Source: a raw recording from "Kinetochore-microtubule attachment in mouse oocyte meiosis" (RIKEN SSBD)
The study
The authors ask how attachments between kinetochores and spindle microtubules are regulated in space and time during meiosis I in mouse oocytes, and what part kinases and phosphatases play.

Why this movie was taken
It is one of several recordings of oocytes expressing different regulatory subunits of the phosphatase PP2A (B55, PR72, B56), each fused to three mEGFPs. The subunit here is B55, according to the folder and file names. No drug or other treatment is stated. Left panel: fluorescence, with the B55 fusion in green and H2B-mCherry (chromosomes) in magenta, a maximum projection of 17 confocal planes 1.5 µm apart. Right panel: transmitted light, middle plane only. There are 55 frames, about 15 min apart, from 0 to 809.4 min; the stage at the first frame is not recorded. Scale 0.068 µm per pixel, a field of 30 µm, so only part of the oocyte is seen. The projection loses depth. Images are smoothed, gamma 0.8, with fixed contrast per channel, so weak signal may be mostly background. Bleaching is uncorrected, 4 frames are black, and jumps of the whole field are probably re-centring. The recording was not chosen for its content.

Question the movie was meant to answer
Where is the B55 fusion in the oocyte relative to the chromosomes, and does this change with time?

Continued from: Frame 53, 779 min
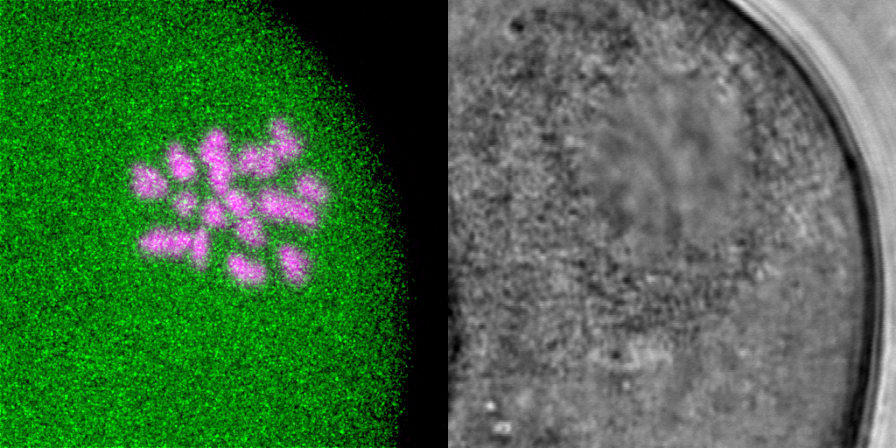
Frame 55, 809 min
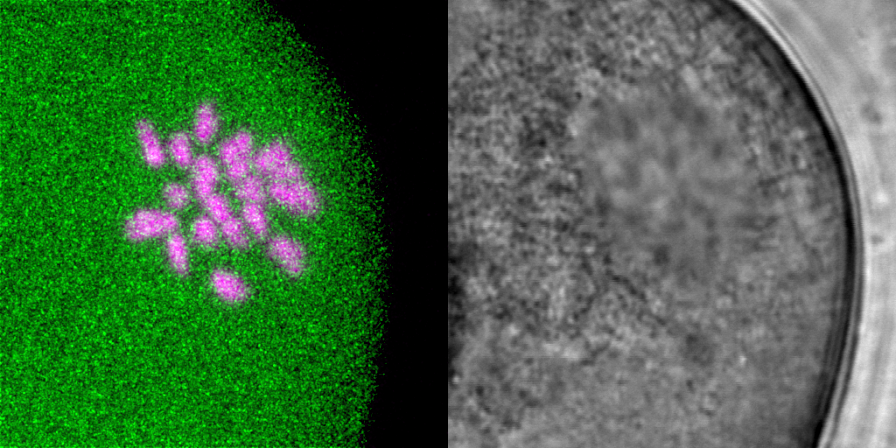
The oocyte ends the recording about 6.2 h after anaphase I, still in a prometaphase II-like state. By 794 min the retained chromosomes separate into more distinct bodies, and at 809 min many still share a diagonal long axis. Pulling on sister kinetochores toward opposite poles could hold them in this direction, although tilt could contribute. About 17–19 H2B-marked bodies span roughly 13 by 13 µm, as extended along their shared direction as across it, with one oriented differently and one drifting outward, so no plate forms. No two sets separate. The surrounding granule-poor zone persists, consistent with a remaining spindle, about 6 µm from the surface.

In other work, mouse oocytes normally arrest with an aligned metaphase II plate. Unstable attachments, imaging stress or fusion overexpression could explain its absence here, but this oocyte alone cannot decide.

The B55 fusion stays diffuse around the chromosomes. At no stage in this movie does it visibly gather at chromosomes or kinetochores, though weak local pools could be missed.

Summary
In a mouse oocyte, microtubules move and align bivalents as attachments form and are corrected; cohesin cleavage then lets homologues part, and an unequal division discards one set.

This oocyte began with entangled, condensed bivalents, probably in early prometaphase I (0 min). They compacted and spread by 120 min, gathered into a loose belt by 150–225 min, and dispersed again by 330 min. Without a tight plate, homologues separated abruptly between 420 and 435 min. One set entered a bulge (450 min) that became a large, probably fully separated polar body by about 495–540 min. Its chromosomes stayed condensed while their ring broke into clumps, then changed little after about 630 min.

The retained set, clearly visible from 585 min, shuffled while keeping a partly shared orientation, probably around a meiosis II spindle, but formed no tight plate by 809 min. Microtubules and attachments were unlabelled, so the forces are inferred.

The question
The B55 fusion is diffuse in the cytoplasm, surrounding the chromosomes and filling the spaces between them. I saw no kinetochore-like spots or chromosomal enrichment in prometaphase I (0 min), anaphase I (435 min), or around the retained set (674 and 809 min). In a companion oocyte the B56 fusion formed more than 30 distinct spots on the bivalents, so recruitment of that strength would have been seen.

The pattern did not visibly change with stage, but the amount of signal did. It rose until about 60 min, fell about threefold by 390–420 min, then climbed in the oocyte from about 540 min to its early level by 750 min. H2B stayed nearly constant during the fall, so depth does not explain it; lasting bleaching cannot explain the recovery. Loss followed by new synthesis is plausible. Of two sister oocytes with this fusion, both dimmed and one clearly recovered.

The movie answers the question partly: strong, lasting recruitment is unlikely here, but projection, noise, missing kinetochore markers and 15 min sampling could hide weak or brief pools.

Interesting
1. Anaphase I followed poor alignment (330–435 min). The spindle checkpoint may have been satisfied, or been too weak to wait; in other work, rare misaligned bivalents do not stop this division [PMC3898714]. Loose alignment is fairly certain; the cause is not. A later metaphase II plate formed in one sister oocyte with this fusion but not clearly in another, so the fusion alone need not prevent alignment. Labelled kinetochores and Mad2, cold-stable microtubules and chromosome counts afterwards would test this, with uninjected and H2B-only controls.

2. The polar body was nearly 30 µm across, with restless, condensed chromosomes (480–570 min). Its size is fairly certain. Weak spindle migration or protrusion after anaphase onset could explain it, since failure of either enlarges polar bodies [PMC6168559]; residual microtubules could move the chromosomes. Whole-oocyte imaging of tubulin and actin, with brief nocodazole after division, would test both ideas.

3. The fusion faded to near background around the polar body's chromosomes while brightening in the oocyte (540–674 min). The polar body's H2B stayed bright, so loss without resupply is more likely than thin cytoplasm; confidence is moderate. Ratios to a co-injected inert fluorescent protein, in full-depth stacks, would test this.

